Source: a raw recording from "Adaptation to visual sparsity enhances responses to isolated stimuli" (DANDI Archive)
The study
The authors image genetically targeted neurons of the motion-vision pathways in the optic lobe of living, head-fixed flies viewing light and dark patterns. They ask whether and how these neurons adapt to stimulus sparsity, that is, whether contrast changes are rare and isolated or dense. The optic lobe is built of repeating columns, neighbouring columns serving neighbouring points of the visual field.

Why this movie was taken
It is one of many recordings across ON- and OFF-pathway cell types, not chosen for what it shows; it may be uneventful. Tm1 neurons (OFF-pathway medulla cells) express GCaMP6f (brighter = more calcium) in a female, 2-7 days old (R41G07AD/R74G01DBD split driver). One optical plane. Top: fluorescence, fixed contrast. Bottom: difference from each pixel's median over the clip (grey none, white brighter, black dimmer). The clip is one minute (0-59.69 s, 195 frames, about 0.31 s each, four raw frames averaged), starting 2.9 min into a 15 min recording; times assume 13 frames/s (the file also gives 3). Stimulus identity and times are not recorded; scale unknown. Averaging and smoothing blur fast events. Speckle is photon noise; paired black-white edges may be tissue motion, faint stripes stray stimulus light. Bleaching was not corrected.

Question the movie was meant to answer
Does Tm1 calcium change during visual stimulation, and if so where, when and in which direction?

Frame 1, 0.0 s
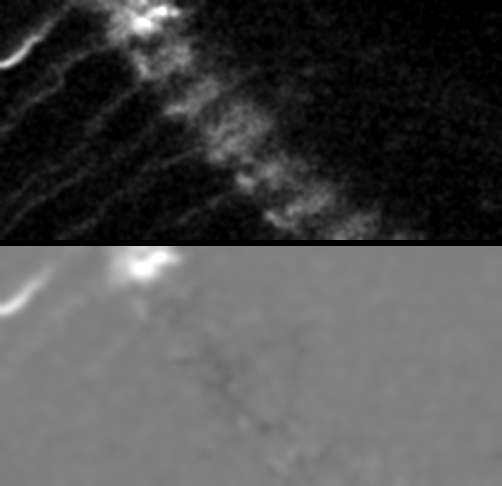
Tm1 neurons are columnar cells of the OFF pathway. Each has its cell body in the medulla cortex, collects input within one medulla column, largely from the lamina cell L2, and sends an axon to the first lobula layer, where its small terminal lies entirely among T5 dendrites (PMC6338461). Earlier work shows that Tm1 depolarises when its point in visual space darkens, admits calcium at its synapses and releases acetylcholine onto T5, where direction selectivity emerges. Here GCaMP6f reports that calcium, so the experiment can ask whether a column's response depends on how often contrast changes there.

Thin, roughly parallel neurites run into a diagonal row of tufted arbors, and no comparably bright neurite leaves the far side, so this plane probably shows axons reaching their lobula terminals, each tuft being about one column, though the layer is not labelled.

The columns are not in the same state. The upper arbor at the end of the row and the outermost axon hold calcium at more than double their clip medians, while the other terminals sit near theirs or slightly below. Without a matching dark edge this is activity rather than tissue movement. Axon and arbor could belong to one Tm1 cell, but the axon heads out of view above the arbor and cannot be traced into it. Whether a dark stimulus or spontaneous activity raised the calcium cannot be told.

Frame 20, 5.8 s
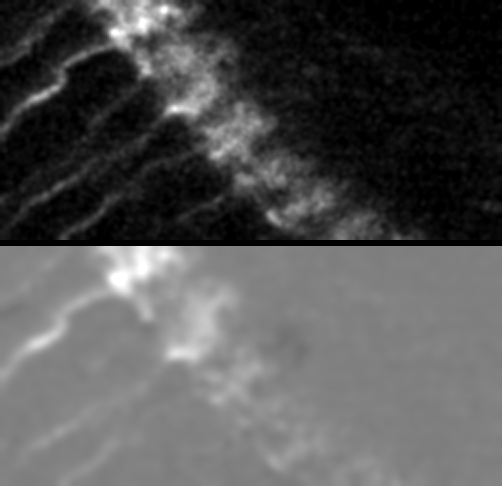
The Tm1 cells are producing brief calcium transients column by column, with quiet gaps between. The axon entering the upper arbor's base reaches about twice its median at 0.3-0.6 s, and by 0.9 s it and the whole tuft are back near rest, about as fast as GCaMP6f can report, though a small focus shift may sharpen the last drop. The two uppermost arbors rise modestly at 1.8 s and are quiet at 3.1 s.

A denser bout then starts. At 4.9 s the second arbor's base and its axon more than double while most of the row stays near baseline. At 5.2 s the outermost axon and a spot at the upper arbor's outer edge flare, at 5.5 s the deep part of the upper tuft follows, and by 5.8 s the base of that tuft and the axon entering it are at three to four times their median, with the third arbor and its axon also raised and weaker rises down the row.

Parts of the upper tuft thus load at different moments, so it may hold terminals of more than one column. Signal shared by axon and terminal points to depolarisation of whole cells, probably by local darkening, though spontaneous activity remains possible. The weakest rises, and the third arbor's altered outline, could partly reflect a focus shift.

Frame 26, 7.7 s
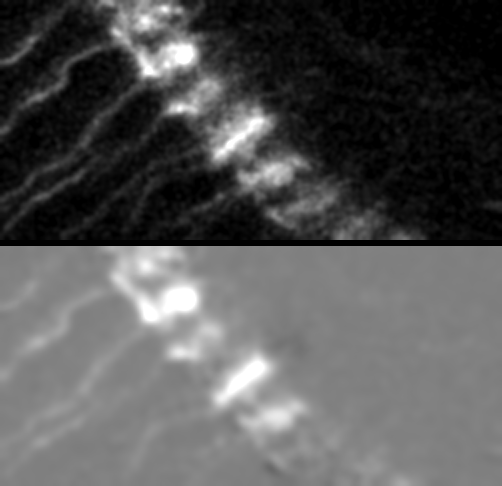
The Tm1 columns keep taking turns: as the first burst clears, separate terminals reload with calcium, and the row becomes active more continuously. The upper arbor's base and its axon do not peak until about 6.2 s, at roughly four times their median, and by 6.8 s the base has fallen to about double, while the fourth, sixth and lower-end terminals rise moderately around 6.5 s and partly settle again. At 7.1 s the deep part of the upper tuft surges, with the outermost axon brighter from 6.8 s. The active patch now lies within the tuft rather than at its base, which supports two Tm1 terminals there.

By 7.7 s the deep tuft has fallen, while the second and fourth arbors flare and the fifth is elevated; the axon leading toward the second rises strongly with it. The third arbor, between the two flares, has stayed moderately raised since 5.8 s and gains little more, so this is neither a smooth wave nor a uniform tissue-wide rise. Probably each cell is following local darkening at its own visual point, as irregular or dense stimulation would produce, but without stimulus timing spontaneous activity remains possible. The fourth arbor's signal fills a narrow strip without a matching dark edge, favouring calcium entry over movement.

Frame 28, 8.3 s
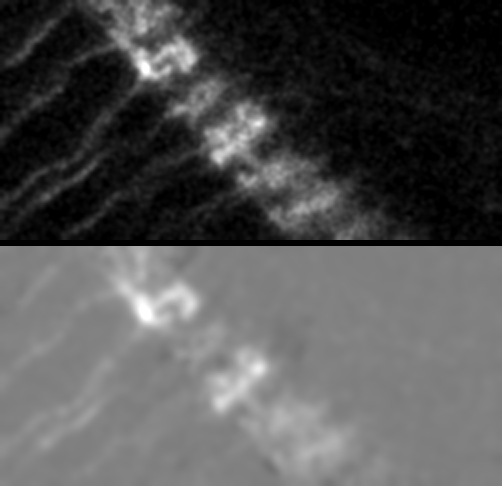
The flare in the second and fourth Tm1 arbors is ending, and calcium is leaving the terminals unevenly. In the second arbor, the patch deep in the tuft loses about half its excess within 0.6 s, while the base, where an axon enters, is still fully raised at 8.3 s. That fits two terminals with different timing better than one cell emptying. The fourth arbor spreads from a narrow strip into a broader tuft at 8.0 s, then dims without returning to its median. The third falls steadily and the fifth fades, while the sixth rises modestly at 8.3 s, so activity again shifts between neighbouring columns.

In the cells that are dimming, calcium entry has probably slowed as depolarisation ends, leaving pumps and buffers, plus GCaMP6f's own decay, to set the fall. Several axons change course or drop out of the plane, so a small focus shift may explain part of the altered arbor shapes and the sixth arbor's weak, diffuse rise.

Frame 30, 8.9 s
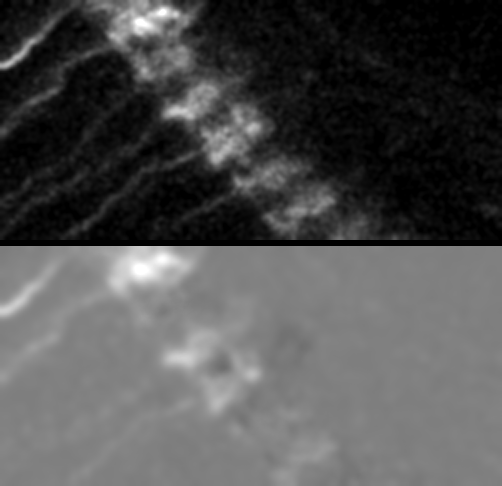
The Tm1 cells hand activity on again: calcium leaves the second arbor while the cell or cells filling the upper tuft load afresh. The second arbor's loop deep in the tuft fades first and its base by 8.9 s, leaving it close to its median. The outermost axon brightens at 8.6 s and further at 8.9 s, when the deep part of the upper arbor surges. The two were also raised within a few tenths of a second of each other around 7 s, so they may be one cell depolarised twice about 1.8 s apart, but the axon leaves the plane before any visible entry into that tuft. The axon entering the upper arbor's base peaks earlier, at 8.6 s, strengthening the case for two cells there. Recurrence suits repeated local darkening, though spontaneous activity remains possible.

The third arbor now rises, strongest at its base, while the fourth declines slowly; a dark patch between them means movement may add to this contrast. The fifth and sixth lose most of their diffuse excess as axons sharpen, supporting a brief focus shift at 8.3 s.

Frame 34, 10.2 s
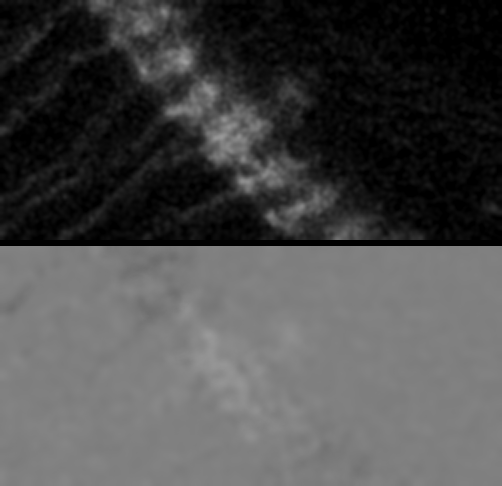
The Tm1 row finishes this bout and falls nearly quiet, with the columns shutting off at different times. The upper arbor loses about half its excess calcium by 9.2 s and most of the rest by 9.5 s, with the outermost axon fading over the same half second. The third arbor peaks around 9.2 s while the axon at its base is also raised, so one depolarised Tm1 cell probably supplies it. It stays raised through 9.8 s, long after the fourth has declined, and the fifth then rises at 9.8 s.

By 10.2 s only a weak, diffuse excess remains around the third to fifth arbors, and the upper arbor and outermost axon sit at or slightly below median. Calcium entry has probably stopped, perhaps because local darkening paused, though spontaneous activity could also lapse. The abrupt last drop may include a focus shift: axons soften and a faint patch appears beyond the row. The slight dips are therefore not good evidence for inhibition.

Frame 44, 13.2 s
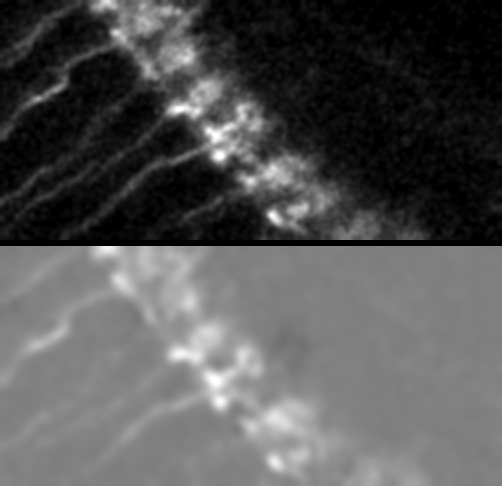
The Tm1 row stays quiet for about two seconds, then many columns load with calcium within about 0.6 s of each other. From 10.2 to 11.7 s the terminals hover near their medians, with only weak, shifting differences. The outermost axon brightens slightly at 12.3 s. By 12.6 s the fifth and sixth arbors rise while the fourth is still slightly below median; at 12.9 s the fifth has nearly doubled, the fourth and its axon follow, and by 13.2 s the upper tuft's base and the third arbor have doubled too. The rise therefore begins in the lower half of the row and reaches the third arbor last. The first to sixth arbors are then all raised, the second least, with a weaker rise farther down. The axons entering the upper, third and fourth arbors brighten too, so whole cells are probably depolarised.

This is the broadest event so far, unlike the earlier turn-taking. A dark stimulus spreading over many columns could drive it; a shared change in fly state is also possible. Neurites sharpen and the patch beyond the row disappears, so refocusing probably exaggerates the rise, but the unequal gains among axons favour real calcium entry in at least some cells.

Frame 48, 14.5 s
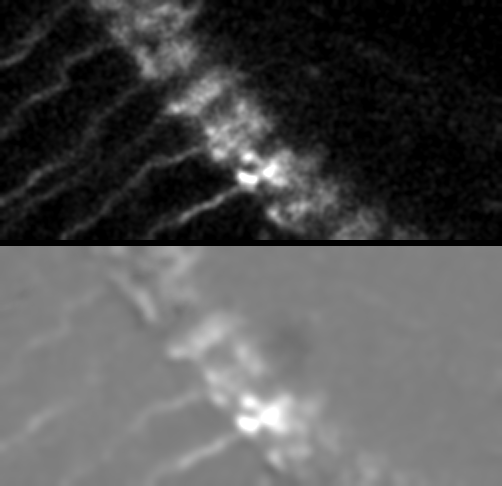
The Tm1 columns let their shared rise end in a staggered way: the upper, third and fourth columns peak together, the upper ones clear first, and the fifth outlasts them. At 13.5 s the upper tuft's base and its axon, the third terminal and the fourth all peak, the fourth's axon reaching almost four times its median. The upper tuft fades from 13.8 s, while the third and fourth hold through 13.8 s, are still about double at 14.2 s and keep only a modest excess at 14.5 s.

The fifth tuft has been nearly double since 12.9 s, so calcium does not arrive there only now. What is new is its base, which climbs at 14.2 s and flares at 14.5 s together with its own axon, without a matching dark edge. One depolarised Tm1 cell probably fills base and axon, and a second terminal, active earlier, may share that tuft.

Because loading began in the fifth and sixth arbors while the last peak also falls in the fifth, a single dark edge sweeping along the row is a poor fit; separate or lasting local darkenings fit better, and chance or spontaneous timing remains possible. Another axon, leading toward the second arbor, brightens slightly at 14.2 s with no comparable terminal flare; its terminal may lie outside this plane.

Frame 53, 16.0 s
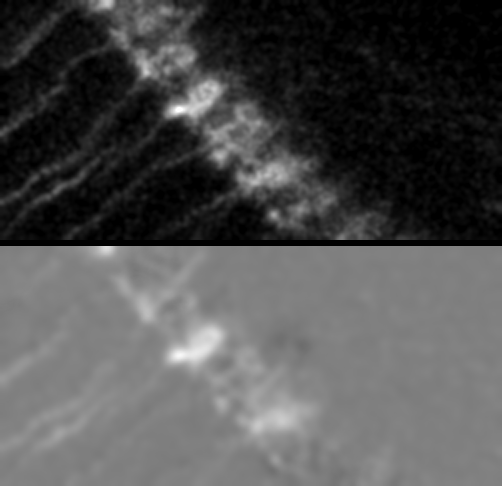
The broad burst ends and the Tm1 columns return to scattered, independent activity. Calcium drains from the fifth arbor's base and axon from 14.8 s, though the outer part of that arbor stays raised through 16.0 s; either its clearance is slower, its input lingers, or it belongs to a second terminal there. Deep in the upper tuft, a terminal meanwhile loads, peaks at 15.4 s and mostly clears by 16.0 s. At 16.0 s the third arbor flares abruptly from base to tip, with an axon apparently leading to it weakly raised at 15.7 s. One depolarised cell probably fills both, although crossing neurites leave this uncertain.

The sequence from fifth to upper to third does not follow a single feature sweeping along the row; separate local darkenings fit better, and spontaneous activity remains possible.

At 15.7 s a spot at the upper arbor's outer edge more than doubles while the outermost axon gains only slightly, after the deep-tuft peak, which passed with that axon near rest. The outermost axon is therefore not a reliable partner of the deep tuft.

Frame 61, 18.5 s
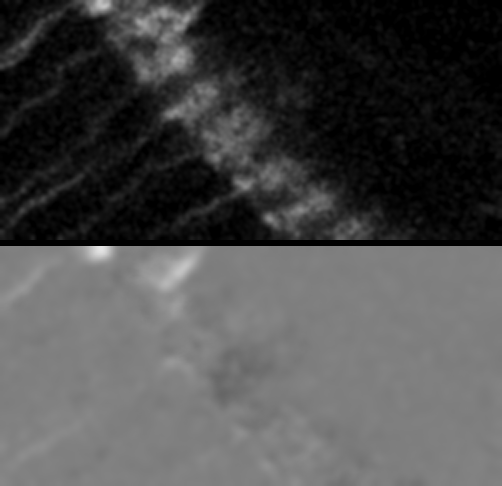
The Tm1 cell supplying the third arbor is depolarised again, more strongly than at 16.0 s, and then falls quiet along with its neighbours. Its terminal loses much of its excess by 16.3 s, reloads by 16.9 s and is strongest at 17.2-17.5 s, while a continuous axon running into its base reaches more than three times its median. This strengthens the one-cell reading I left uncertain. The deep part of the second arbor rises in parallel but peaks slightly earlier, at 17.2 s, so the two columns probably receive overlapping yet separately timed darkening; spontaneous activity remains possible.

The outermost axon and the spot at the upper arbor's outer edge are high together from 16.6 to 17.5 s, while the deep tuft is not. That axon may therefore feed the edge terminal.

By 18.2 s calcium is near baseline in most columns. The edge spot flares again at 18.5 s and the deep tuft rises slightly, but the outermost axon gains almost nothing, so the pairing is not secure. The fourth arbor dips below its median, but the softened neurites suggest a focus shift contributes, so inhibition cannot be inferred.

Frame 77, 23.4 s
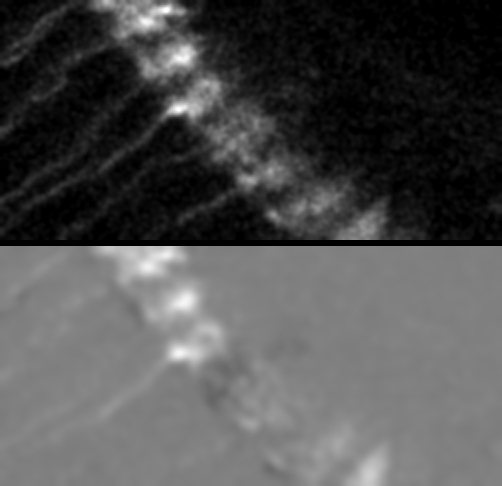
The Tm1 columns alternate near-quiet periods with two brief calcium bursts, the second stronger and confined to part of the row. The upper tuft, edge spot and outermost axon fall to baseline or slightly below by 19.4 s. The fourth arbor's weak rise then, with a ring-shaped profile beyond the row, is probably another terminal layer drifting into focus. The first burst starts at 20.6 s in the second arbor's base, whose axon doubles with it, and in the fifth arbor's base and axon; at 20.9 s the upper and third arbors load instead, and all are quiet again by 21.8 s.

The second burst builds column by column: the upper tuft from 22.8 s, the third arbor and its axon by 23.1 s, then the deep part of the second arbor and a terminal at the lower end of the row by 23.4 s, while the fourth stays near or below median. The third's axon brightens continuously into its base, again supporting one depolarised cell. Darkening of separate groups of visual points could produce this, though spontaneous activity remains possible. Thin dark margins betray slight movement, but the gains far exceed them.

The outermost axon doubles at 20.9 s with the deep upper tuft but without the edge spot, so its terminal remains unsettled.

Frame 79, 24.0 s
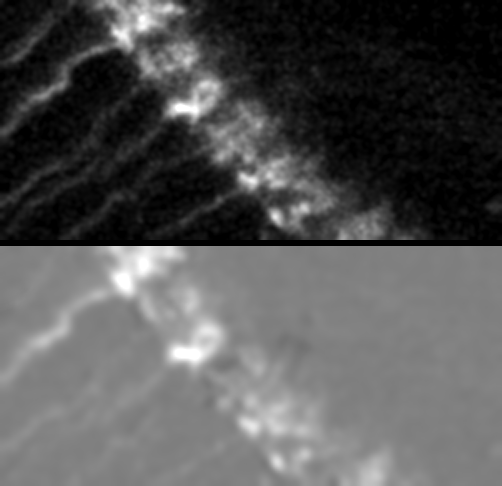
The burst is splitting into its separate Tm1 cells, some already clearing calcium while others are still loading. The second arbor loses about half its excess by 23.7 s, just as the deep part of the upper tuft peaks. The axon entering the upper tuft's base brightens at 23.7 s and strongly by 24.0 s, and the base flares with it. One depolarised cell probably fills both, and its later peak again supports two terminals in that tuft.

The third terminal stays loaded from base to loop, and its axon stays high with it, dimming only slightly by 24.0 s, so that cell is probably still depolarised. The terminal at the row's lower end peaks at 23.7 s and declines by 24.0 s as the fifth arbor loads, the sixth having risen by 23.7 s, with only a modest gain in the fifth's axon.

Staggered darkening at neighbouring visual points would explain these timings, though spontaneous activity remains possible. Arbors sharpen throughout, so refocusing probably inflates the fifth and sixth arbors' gains and may account for the fourth's recovery from its dip.

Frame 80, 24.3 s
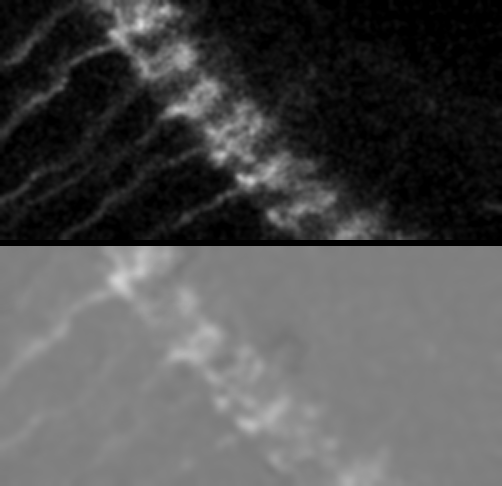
The Tm1 cells that fired the strongest part of this burst are shutting off together, and within about 0.3 s the row evens out to a modest excess of calcium. The third terminal loses more than half of its gain from base to loop, and its axon falls with it. The upper tuft's base and the axon entering it also fall sharply but stay above double. In both columns axon and terminal drop in step, which strengthens the one-cell reading.

Calcium entry has probably stopped in these cells, with extrusion, buffering and GCaMP6f's own decay setting the fall, as would follow the end of local darkening or a lapse in spontaneous activity. The lower-end terminal fades proportionally less, while the fifth arbor loses about half its excess and the sixth more than half.

The fourth arbor shows only a patchy gain as its axon comes into view, so a plane shift probably contributes there and to the third arbor's blurred loop.

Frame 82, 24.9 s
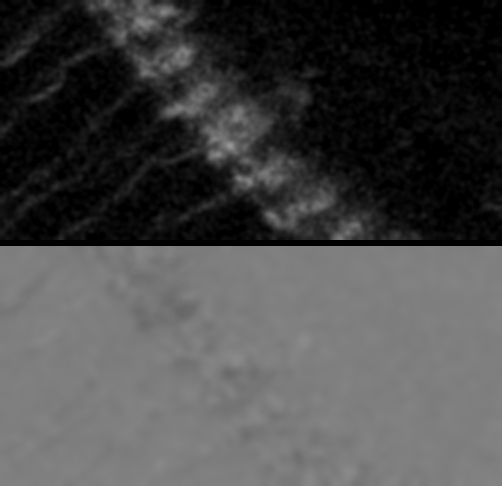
The Tm1 row finishes clearing calcium and returns to rest, with the last cells to load among the last to empty. By 24.6 s the third, fourth and sixth arbors and the lower-end terminal are close to their medians, while the upper tuft, its base axon and a spot at the fifth arbor's base keep a small excess. These too are near baseline by 24.9 s. The base axon and tuft thus fade together again, taking about 0.9 s from their peak, similar to the first clearance in this clip. That is probably GCaMP6f's decay plus calcium extrusion, with no sign of sustained entry.

The second arbor and outermost axon now sit slightly below median. A pause in local darkening, or brightening that hyperpolarises Tm1, could do this. However, axons blur or break up and the faint patch beyond the row returns, so a focus shift probably contributes, and the dips are weak evidence for inhibition. The unaided lapse of spontaneous activity also remains possible.

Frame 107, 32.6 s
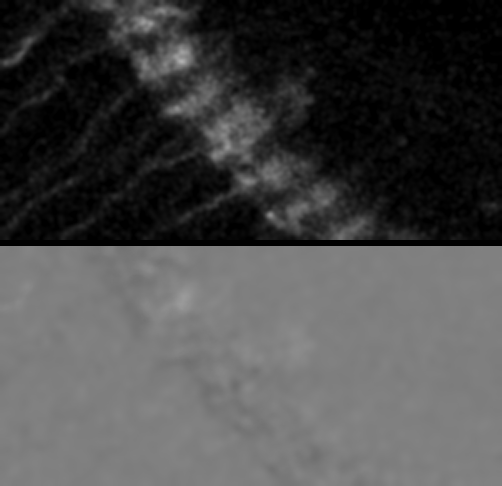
The Tm1 row becomes much quieter, and what activity remains is a series of small, very brief transients toward its upper end. On average only about one arbor in twenty is clearly above rest, where during the preceding bursts it was about one in three. The resting fluorescence of the arbors has slipped only slightly, so bleaching does not explain it, but the patch beyond the row grows brighter and a shift of plane may hide some signal. A change to a sparser or different stimulus, or a change in fly state, could cause it; the movie reports neither.

The upper arbor's base and its axon rise by about a third to a half at 26.5 s, then its deep part by about a third at 27.1 s with the outermost axon near rest. The outermost axon brightens at 27.4-27.7 s, again at 28.6-29.2 s and most strongly at 30.2 s, returning to rest between, so these are repeated transients rather than one build-up. The deep upper tuft joins the last two modestly, and the deep part of the second arbor joins at 29.2 s. Upper arbor and axon can therefore fire together or separately, and one cell is not established.

Local darkening is probable, spontaneous activity possible. At 31.4 s the ring-shaped patch beyond the row is brighter as the upper arbors dip, so a focus shift may deepen the dips. At 32.3-32.6 s the second arbor gains slightly at its outer side.

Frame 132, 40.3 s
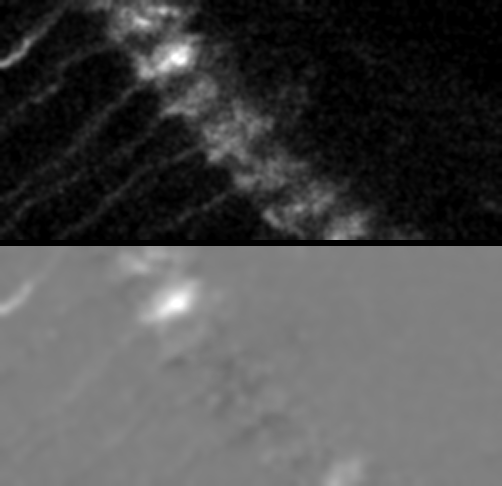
Three brief Tm1 events stand out against a mostly quiet row. At 36.9 s the third arbor's base doubles together with the axon entering it, stays raised at 37.2 s and is nearly clear by 37.8 s, while its neighbours stay at or below rest apart from a weak rise in the sixth; one depolarised cell probably fills both. At 39.1 s the second arbor's base flares with its own continuous axon, while its loop and the third arbor gain about half and the fourth less. That base and axon are back at rest by 39.7 s. At 40.3 s the deep part of the second arbor surges instead, with the lower-end terminal, which also rose at 35.1 s. Two parts of one tuft loading about a second apart suggests that more than one terminal shares it.

Each event is largely over within a second, as isolated depolarisations would be. Local darkening is probable, spontaneous activity possible.

The upper two arbors dip at 33.8 and 37.8 s with nearly identical paired edges, as the patch beyond the row brightens. That repetition favours tissue movement over inhibition.

The outermost axon fires repeatedly, at 35.1, 36.3, 38.5, 39.1 and 40.3 s, strongest at 38.5 s, while the upper arbor gains only modestly. Because it heads out of view above that arbor, its terminal may lie outside the field.

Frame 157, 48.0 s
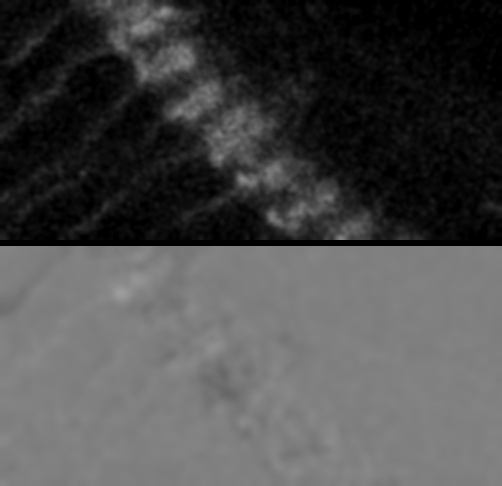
The Tm1 row produces one more distributed burst, lasting little more than one sample, and afterwards only small, brief events. The second arbor has cleared its deep calcium by 40.9 s, and bright margins along the row at 41.5 s point to tissue movement. At 42.8 s the upper and second arbors, the fifth arbor's base, the outermost axon and the lower-end terminal are all loaded, the last two more than doubled, while the third and sixth gain little. The fifth's axon brightens continuously into its base, again supporting one depolarised cell. Most of this is gone by 43.1 s, so the cells were depolarised briefly and almost together. Darkening at several separate visual points probably drives this patchy pattern, though spontaneous activity remains possible.

By 44.3 s these terminals are at or slightly below their medians. At 45.2 s the deep part of the second arbor rises by more than half with smaller gains in the lower-end terminal and the fourth's axon; by 45.5 s it has faded and movement margins return. At 46.2-46.5 s the outermost axon and the axon entering the upper tuft's base brighten by about half with little gain in the terminals. The row is almost flat at 46.8 s, and by 48.0 s only a small spot at the upper arbor's base is raised, with a trace in the axon entering it.

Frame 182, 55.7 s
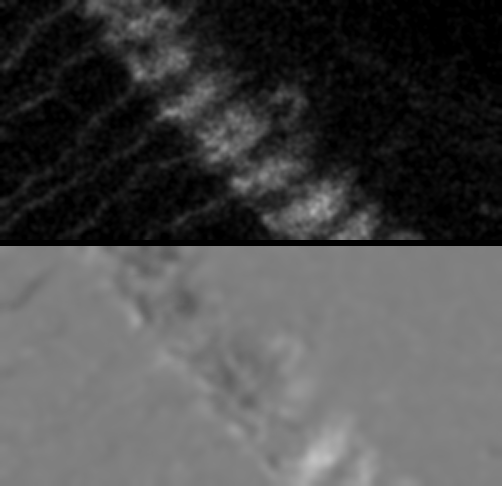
The Tm1 row stays near rest apart from small, brief events, then loads calcium first toward its upper end and later at its lower end. At 49.8-50.2 s the second arbor's base rises by about half together with the axon entering it, so one cell is probably depolarised. At 51.1-51.4 s the lower-end terminal gains about a third; otherwise the terminals show only slight dips or, at 51.7 s, the paired margins of tissue movement. At 53.2 s the deep part of the second arbor rises by about 40% while its base and axon gain little or nothing, again supporting a separate terminal in that tuft. The outermost axon nearly doubles, and the fifth's axon brightens by about half with a small rise in its arbor, so several cells are probably depolarised.

The terminal gains are gone by 53.5 s, though the outermost axon fires once more at 54.2 s. From 55.1 s the sixth arbor begins to load and stays about 40% above rest at 55.4-55.7 s, with a weaker rise in the lower-end terminal by 55.7 s. Movement margins run along the row, but the sixth's broad gain exceeds them, so calcium entry is likely, although its axon is not seen to confirm it. Separate local darkenings could drive these events; spontaneous activity remains possible. The upper arbors' dips accompany that shift and the patch beyond the row, so they do not establish inhibition.

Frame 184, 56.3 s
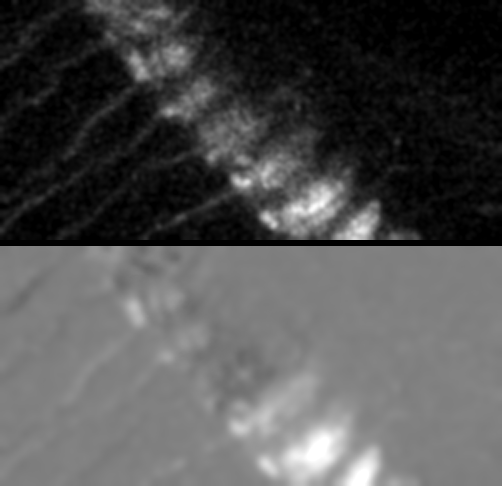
Calcium entry continues in the lower Tm1 columns, and the burst spreads from the sixth arbor to its neighbours on both sides. The sixth, already loaded at 55.7 s, climbs through 56.3 s along its length. The lower-end terminal surges by 56.0 s, and the fifth follows mainly at 56.3 s, with a hot spot at its base and a faint gain in its axon, so depolarisation of that cell is likely. The sixth's continued rise as the movement margins fade strengthens my calcium-entry reading.

Spreading both ways argues against a single narrow dark edge sweeping along the row. A broader or expanding dark region, or separate local darkenings, could produce it, though spontaneous activity remains possible.

The second arbor's base and its axon also rise modestly by 56.3 s, while the fourth arbor and outermost axon stay slightly below median. As neurites sharpen and the patch beyond the row fades, refocusing probably inflates the small basal spots but cannot readily explain such unequal gains.

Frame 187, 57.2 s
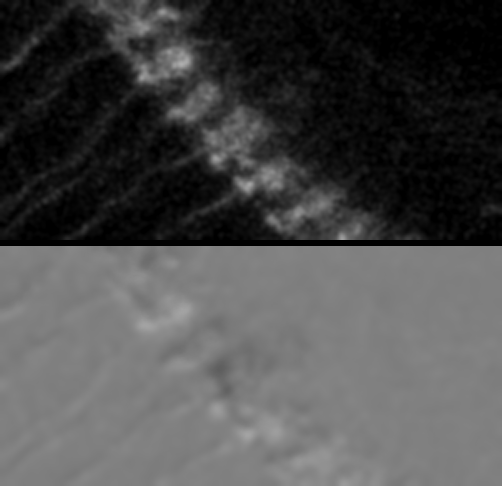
The lower Tm1 columns are shutting off in the order they loaded. The sixth arbor and lower-end terminal are already losing calcium at 56.6 s, just as the fifth arbor's base peaks and its axon brightens continuously into it. That axon signal firms up what was only a faint hint at 56.3 s: one depolarised cell probably fills both.

All three arbors then fall steeply together by 56.9 s, the fifth's axon dimming too, and only a weak excess remains at 57.2 s. The clearance takes well under a second, as after earlier bursts, so calcium entry has probably stopped, leaving extrusion and GCaMP6f's own decay. An end to local darkening would explain this; so would a lapse in spontaneous activity.

The second arbor's base and axon fade by 56.9 s, then the base and deep part regain a modest excess at 57.2 s. Paired margins around the third and fourth arbors suggest movement contributes to that gain, and to the fourth's dip.

